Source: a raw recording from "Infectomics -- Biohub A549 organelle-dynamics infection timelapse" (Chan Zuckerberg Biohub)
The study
The archive films live A549 human lung adenocarcinoma cells carrying fluorescent reporters, in 3D over time on Mantis, a combined label-free and light-sheet microscope, with or without virus. With this marker there are 45 dengue fields (five wells) and 9 uninfected control fields (one well).

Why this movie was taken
It is one field of the dengue set, well B2, MOI 5; nobody chose it for what it shows, and it may be uneventful. Left panel: light-sheet fluorescence, green = SEC61B (endoplasmic reticulum), magenta = pAL40 (viral infection reporter). From general knowledge, not the record, flavivirus sensors of this kind are anchored in the endoplasmic reticulum and move into the nucleus once the viral protease cuts them. Right panel: label-free phase of the same field, one plane. 67 frames, 30 min apart, 3 to 36 h after infection (taking the archive's 'hours post perturbation' as the first frame); 0.227 µm per pixel. Fluorescence is a projection that may not span the cells' whole depth, reduced in size, gamma 0.7, fixed contrast; the brightest parts can saturate. Bleaching, drift and focus are uncorrected. Fields of one well can overlap, so they are not independent replicates.

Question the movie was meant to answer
Do the infection reporter, the endoplasmic reticulum and the cells' shape or number change over this period, and if so when and in which cells?

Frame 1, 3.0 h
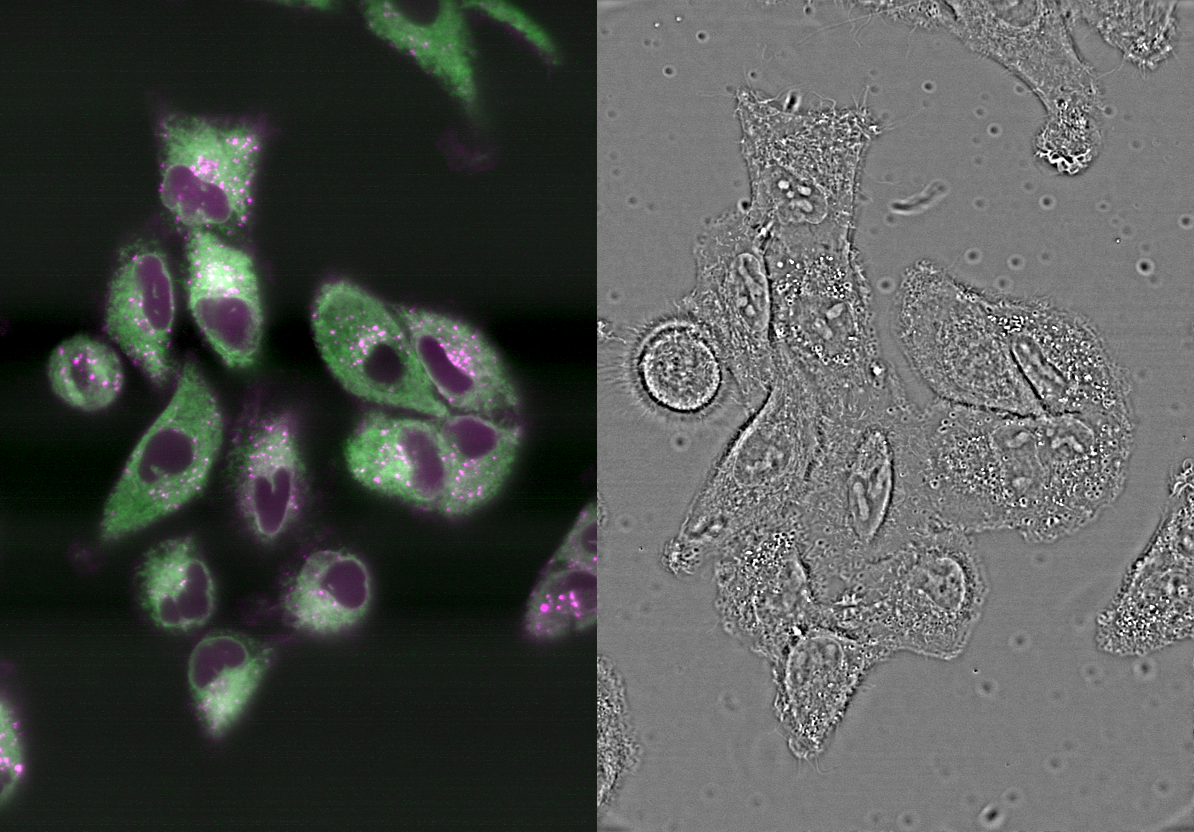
These A549 lung epithelial cells carry their own readout of dengue infection. SEC61B, a subunit of the translocon through which new proteins enter the endoplasmic reticulum (ER), marks that network as a mesh through the cytoplasm, densest beside the nucleus and continuous with the nuclear envelope, which shows as a thin rim. Dengue depends on this organelle: in other work, its genome is translated there as one polyprotein, cut partly by the viral NS2B-NS3 protease, and copied in pockets of remodelled ER membrane. If pAL40 is the usual ER-anchored sensor, that protease should release it into the nucleus, as in a published dengue reporter of this design (PMC9640912), so the movie tests when, and in which cells, this occurs.

At 3 h the cells look healthy: most are spread and touching neighbours, with clear nucleoli and no collapse of the ER. pAL40 already sits weakly in many nuclei, at levels that differ between cells; one nucleus in the group of four is nearly empty. So early after entry, this is probably baseline leak or uncut-sensor background rather than protease activity, and only a rise above it would count. Bright pAL40 puncta, clustered near some nuclei, may be lysosomes or reporter aggregates. One cell is round on fine retraction fibres, with SEC61B around a dark centre and no nuclear outline, so it is probably in mitosis.

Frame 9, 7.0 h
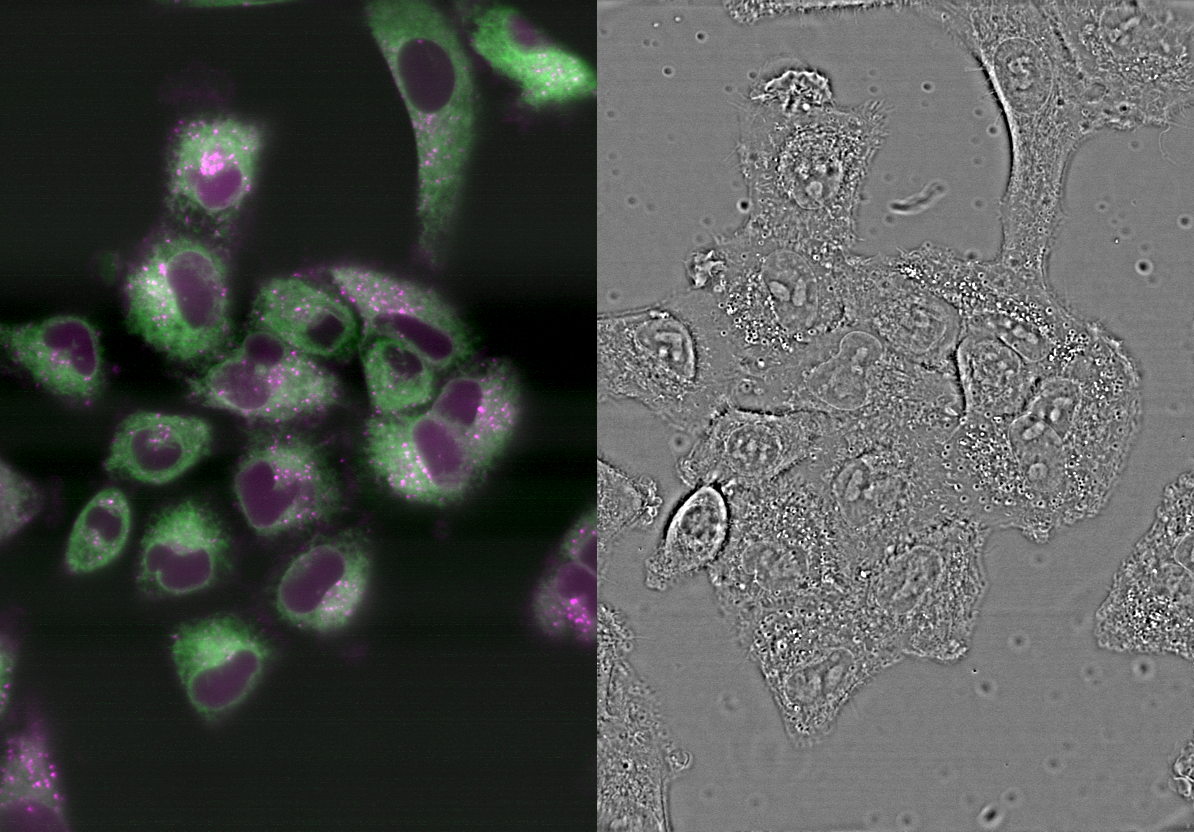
The cells are still dividing and moving normally, with no clear sign that the viral protease is active. Three A549 cells divide. The round cell on retraction fibres is already two flattening neighbours by 3.5 h, their nuclei still creased by SEC61B-lined folds, as happens when the envelope has just reformed. The cell with the nearly empty nucleus in the group of four is also two compact daughters by 3.5 h. The angular cell on the opposite side of the cluster rounds by 5.5 h and is two cells by 6.0 h; at 5.5 h SEC61B surrounds its dark centre, as expected when mitotic ER is kept off the chromosomes and spindle. The daughters flatten again within about an hour or two and regain an ER mesh around a nucleus. A cell above extends down to the group.

Nuclear pAL40 remains dim and uneven, with the daughters of the last two divisions among the dimmest. In the topmost cell, pAL40 puncta gather beside the nucleus, fitting lysosomes or aggregates rather than nuclear release.

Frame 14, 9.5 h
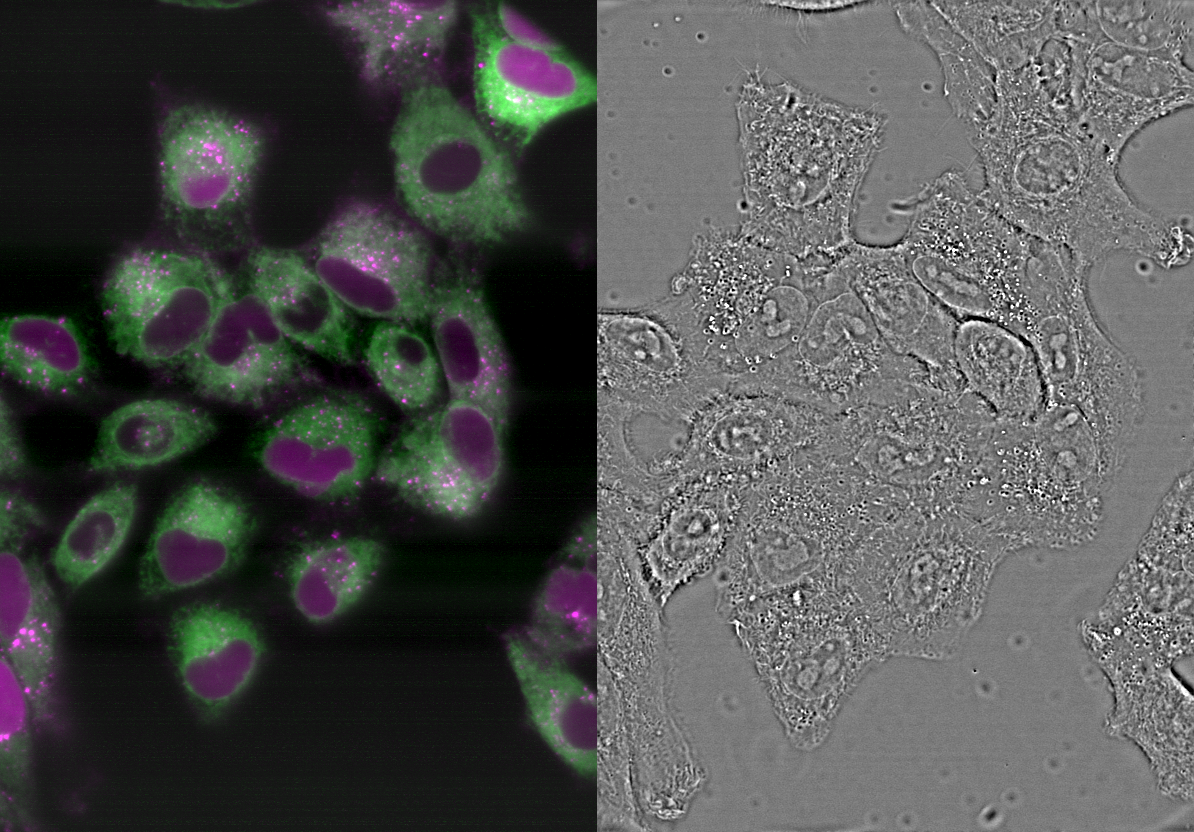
A few A549 cells now show the first shifts in pAL40 that could mean viral protease activity. The central cell with the indented nucleus changes most clearly: between 7.0 and 9.5 h its cytoplasm loses about half its pAL40 relative to SEC61B, while its nucleus brightens and enlarges. Loss outside with gain inside is what cutting an ER-anchored sensor should produce; spreading alone would thin both markers together. In the SEC61B-bright cell at the upper corner, the nucleus is clearly brighter than its neighbours' by 8.0 h and stays so. A left-edge cell entering the field has a similarly bright nucleus by 9.5 h, and the topmost cell rises more modestly. This spread would fit cells reaching viral translation at different times. However, both brightest cells moved into view, so higher reporter expression or a change in depth could contribute to theirs. The recent daughters stay dim.

SEC61B shows no consistent ER collapse or new clustering, so any protease activity precedes gross ER remodelling. Motility also persists: the upper cell retracts its tail by 8.0 h, then spreads back to the group, and two overlapping cells at the cluster's edge slide apart. The topmost cell's perinuclear puncta loosen by 8.0 h but stay beside the nucleus, which fits mobile vesicles better than one fixed aggregate.

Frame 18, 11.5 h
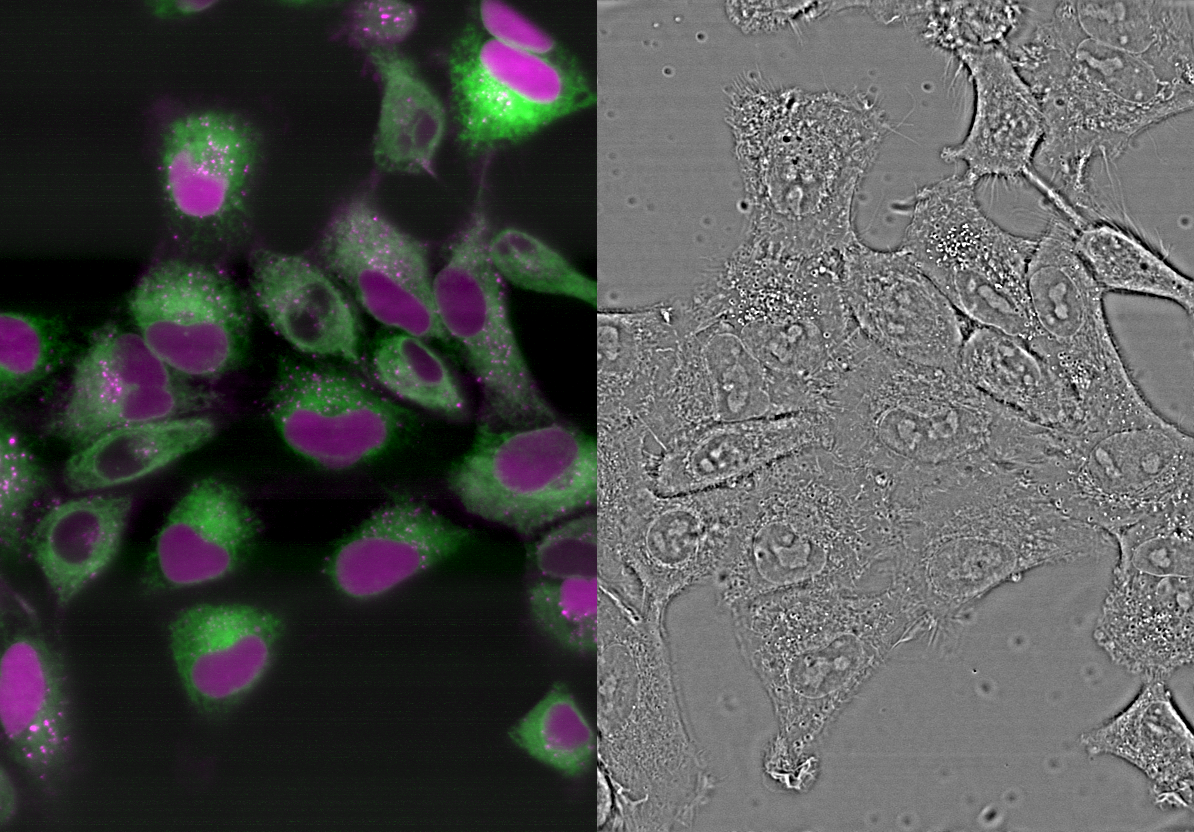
Two A549 cells now give convincing signs of viral protease activity. In the topmost cell, nuclear pAL40 rises by about half from 9.5 to 11.5 h while the cell stays in place, and its cytoplasm loses about a quarter of its pAL40 relative to SEC61B. In the central cell with the indented nucleus, the nucleus brightens less but enlarges, and its cytoplasm has lost still more: by 11.5 h little diffuse pAL40 is left outside the nucleus. Gain in the nucleus with loss outside is what NS2B-NS3 cutting an ER-anchored sensor should produce, and higher expression alone would not, though nuclear shape or depth may contribute. The upper-corner cell stays brightest. Many neighbours still keep pAL40 in the cytoplasm, so infection looks unsynchronised.

Cells with dimmer nuclei still divide. The broad upper cell retracts and loses its clear nucleus by 10.5 h, is two round daughters at 11.0 h, and by 11.5 h these flatten, dim-nucleated, joined by a thin strand, probably a late cytokinetic bridge. A cell at the lower edge rounds at 10.0 h and splits by 10.5 h. The ER shows no collapse in the brightening cells.

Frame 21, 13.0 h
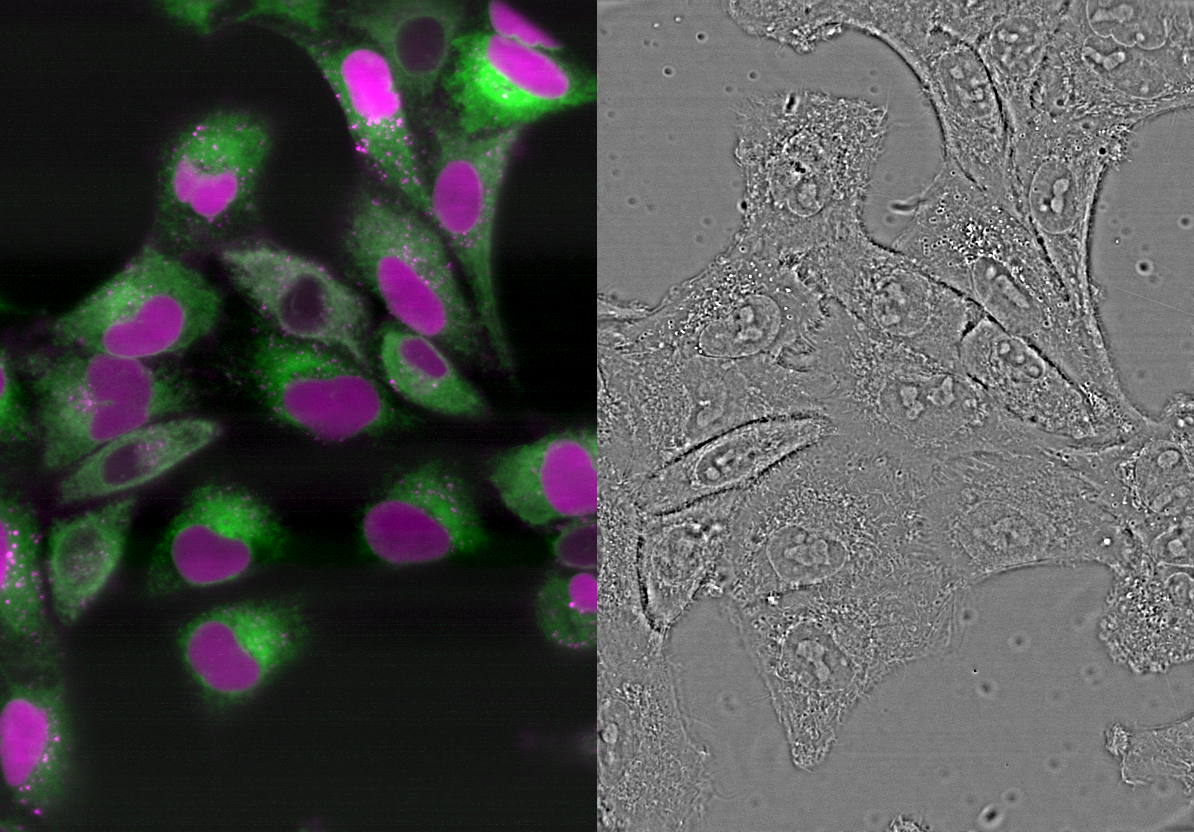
The nuclear pAL40 rise is spreading to more A549 cells, as expected if dengue protease activity starts at different times in different cells. The two neighbours right of centre, one with an elongated nucleus and one stretching upward, brighten in the nucleus from 11.5 to 13.0 h, the elongated one nearly doubling, while their cytoplasm turns from mixed signal to mostly SEC61B. That shift again favours sensor cutting over increased expression. The cell above the central-left group and one at the right edge follow. A cell spreading in from the top has the brightest new nucleus, but its onset is uncertain because it entered from outside.

The neighbour between these cells keeps an almost empty nucleus and cytoplasmic pAL40, a useful internal contrast. A small lower-left cell loses nuclear signal, perhaps through shape change or approaching division.

The topmost responder plateaus, its nucleus now deeply indented beside dense ER; whether infection causes this is unclear. Elsewhere the ER stays intact. The dividing pair's strand stretches at 12.0 h as one daughter leaves; the remaining daughter stays dim.

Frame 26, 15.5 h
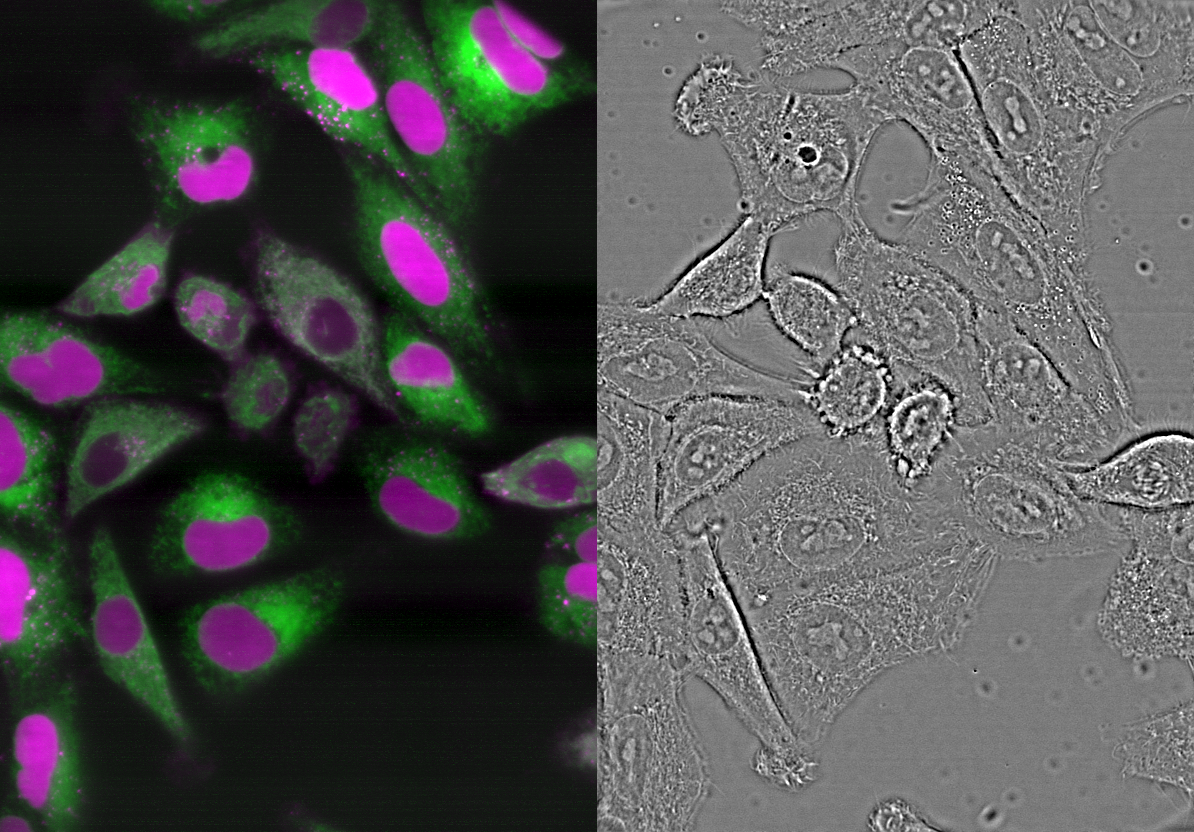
Cells already called responders are still dividing, so protease activity, if present, has not stopped their cell cycle. The cell above the central-left group and the central cell with the indented nucleus both retract by 15.0 h, and each is a pair of small daughters by 15.5 h. The central cell's pAL40 spreads through the cytoplasm at 15.0 h while SEC61B turns patchy, as expected once the nuclear envelope opens. A right-edge responder may be dividing too: its nucleus dims as it contracts.

This weakens an earlier inference: division alone can empty nuclei of pAL40, so dim nuclei need not mean uninfected, and nuclear gain with cytoplasmic loss could be re-import after division. The steady rise in the elongated-nucleus cell and now its smaller neighbour, neither seen dividing here, remains compatible with cutting. The lower-left cell also regains nuclear signal, without dividing.

The topmost cell ruffles, and a round vacuole lacking both markers now presses into its nuclear indentation, perhaps a macropinosome.

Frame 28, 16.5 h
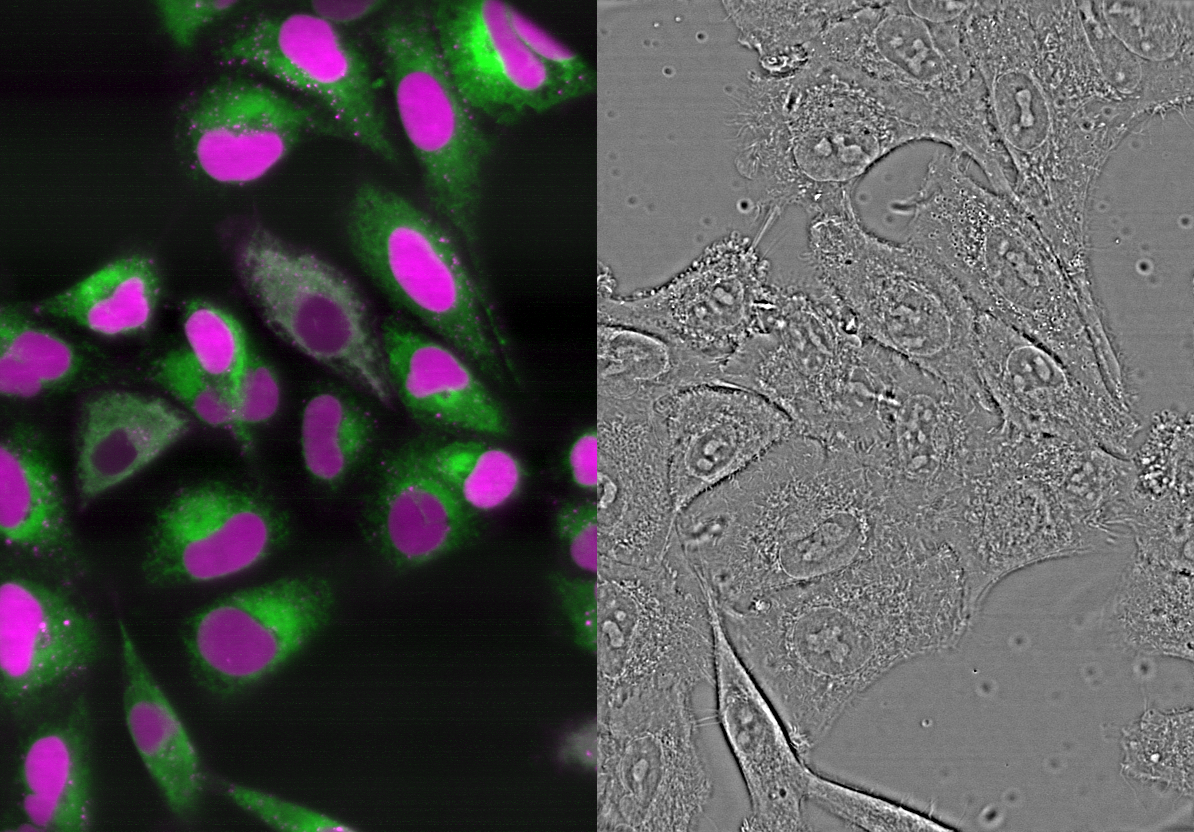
The newly divided responders quickly refill their nuclei, implying that their pAL40 was already soluble and import-competent, as a protease-cut sensor should be. In both sister pairs, pAL40 is mostly nuclear by 16.0 h, leaving SEC61B dominant outside, and the daughters flatten as their ER settles beside the nucleus. Sisters resemble each other, one pair bright and the other dimmer, as if sharing the parent's pool. The right-edge responder divided too, giving two bright nuclei.

This qualifies my last caution: division empties these nuclei only briefly, so persistently dim ones more probably hold uncut sensor. The cell with the almost empty nucleus and the angular one at left still keep pAL40 in the cytoplasm. Refilling alone, though, does not show new cutting.

The topmost cell's vacuole shrinks and is gone by 16.5 h, and its nucleus rounds out, so that indentation was reversible compression rather than lasting viral damage.

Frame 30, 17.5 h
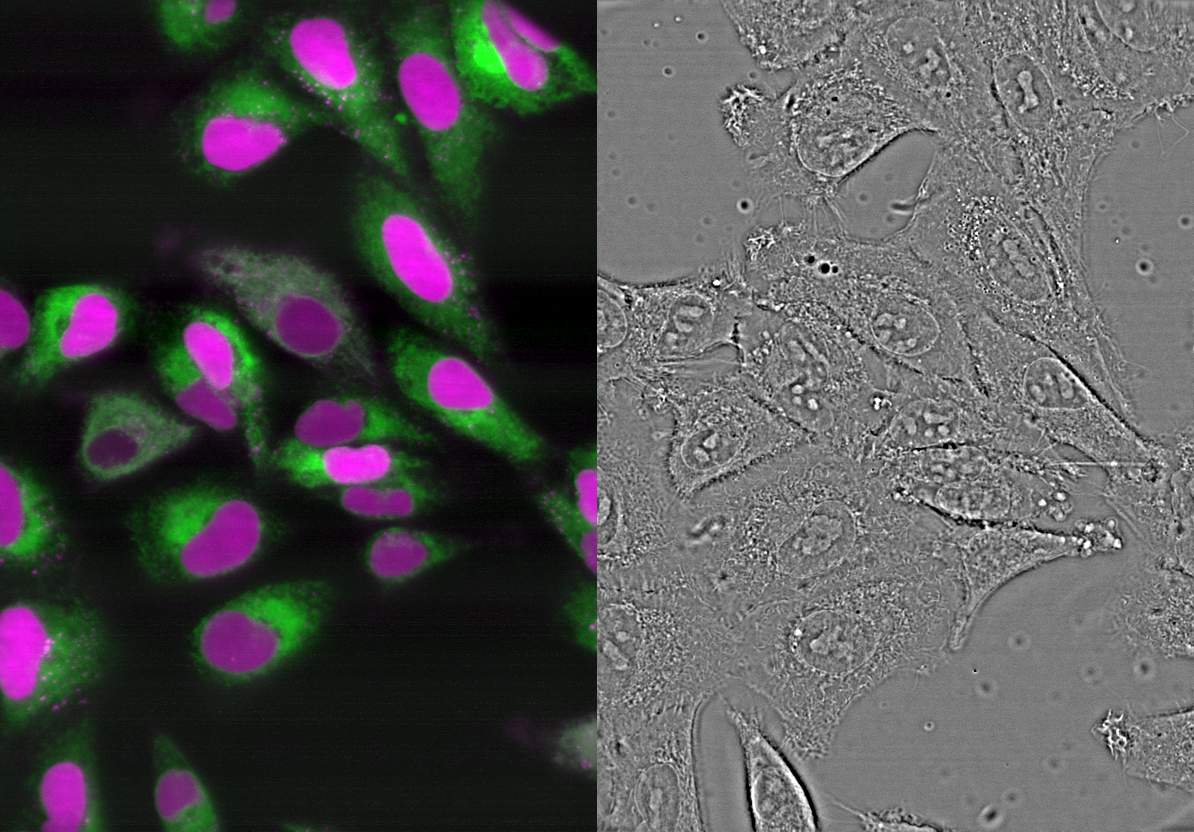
The cell cycle continues, and one more division shows how quickly nuclear pAL40 is recaptured. The right-of-centre cell with the grooved, moderately dim nucleus rounds up by 17.0 h with chromosomes aligned across its middle. pAL40 has spread through the cell, and SEC61B lies in patches around a dark centre, as expected for open mitosis. By 17.5 h two daughters have separated side by side next to the lower gap, and both nuclei hold pAL40 at similar levels, close to the parent's. Refilling within 30 minutes of metaphase fits active import of a soluble pool, not a fresh round of protease cutting. The bright-nucleus neighbour lies against the pair on the side away from the gap and probably played no part in the division.

The cell beside the central group may be leaving the non-responders: its nuclear pAL40 rises by about half from 16.5 to 17.5 h without division, although its cytoplasm still holds mixed signal. The angular cell shows no convincing gain. The spindle-shaped lower cell pulls in its long tail, leaving retraction fibres, then elongates again with its nucleus intact: migration, not mitosis. The ER shows no collapse.

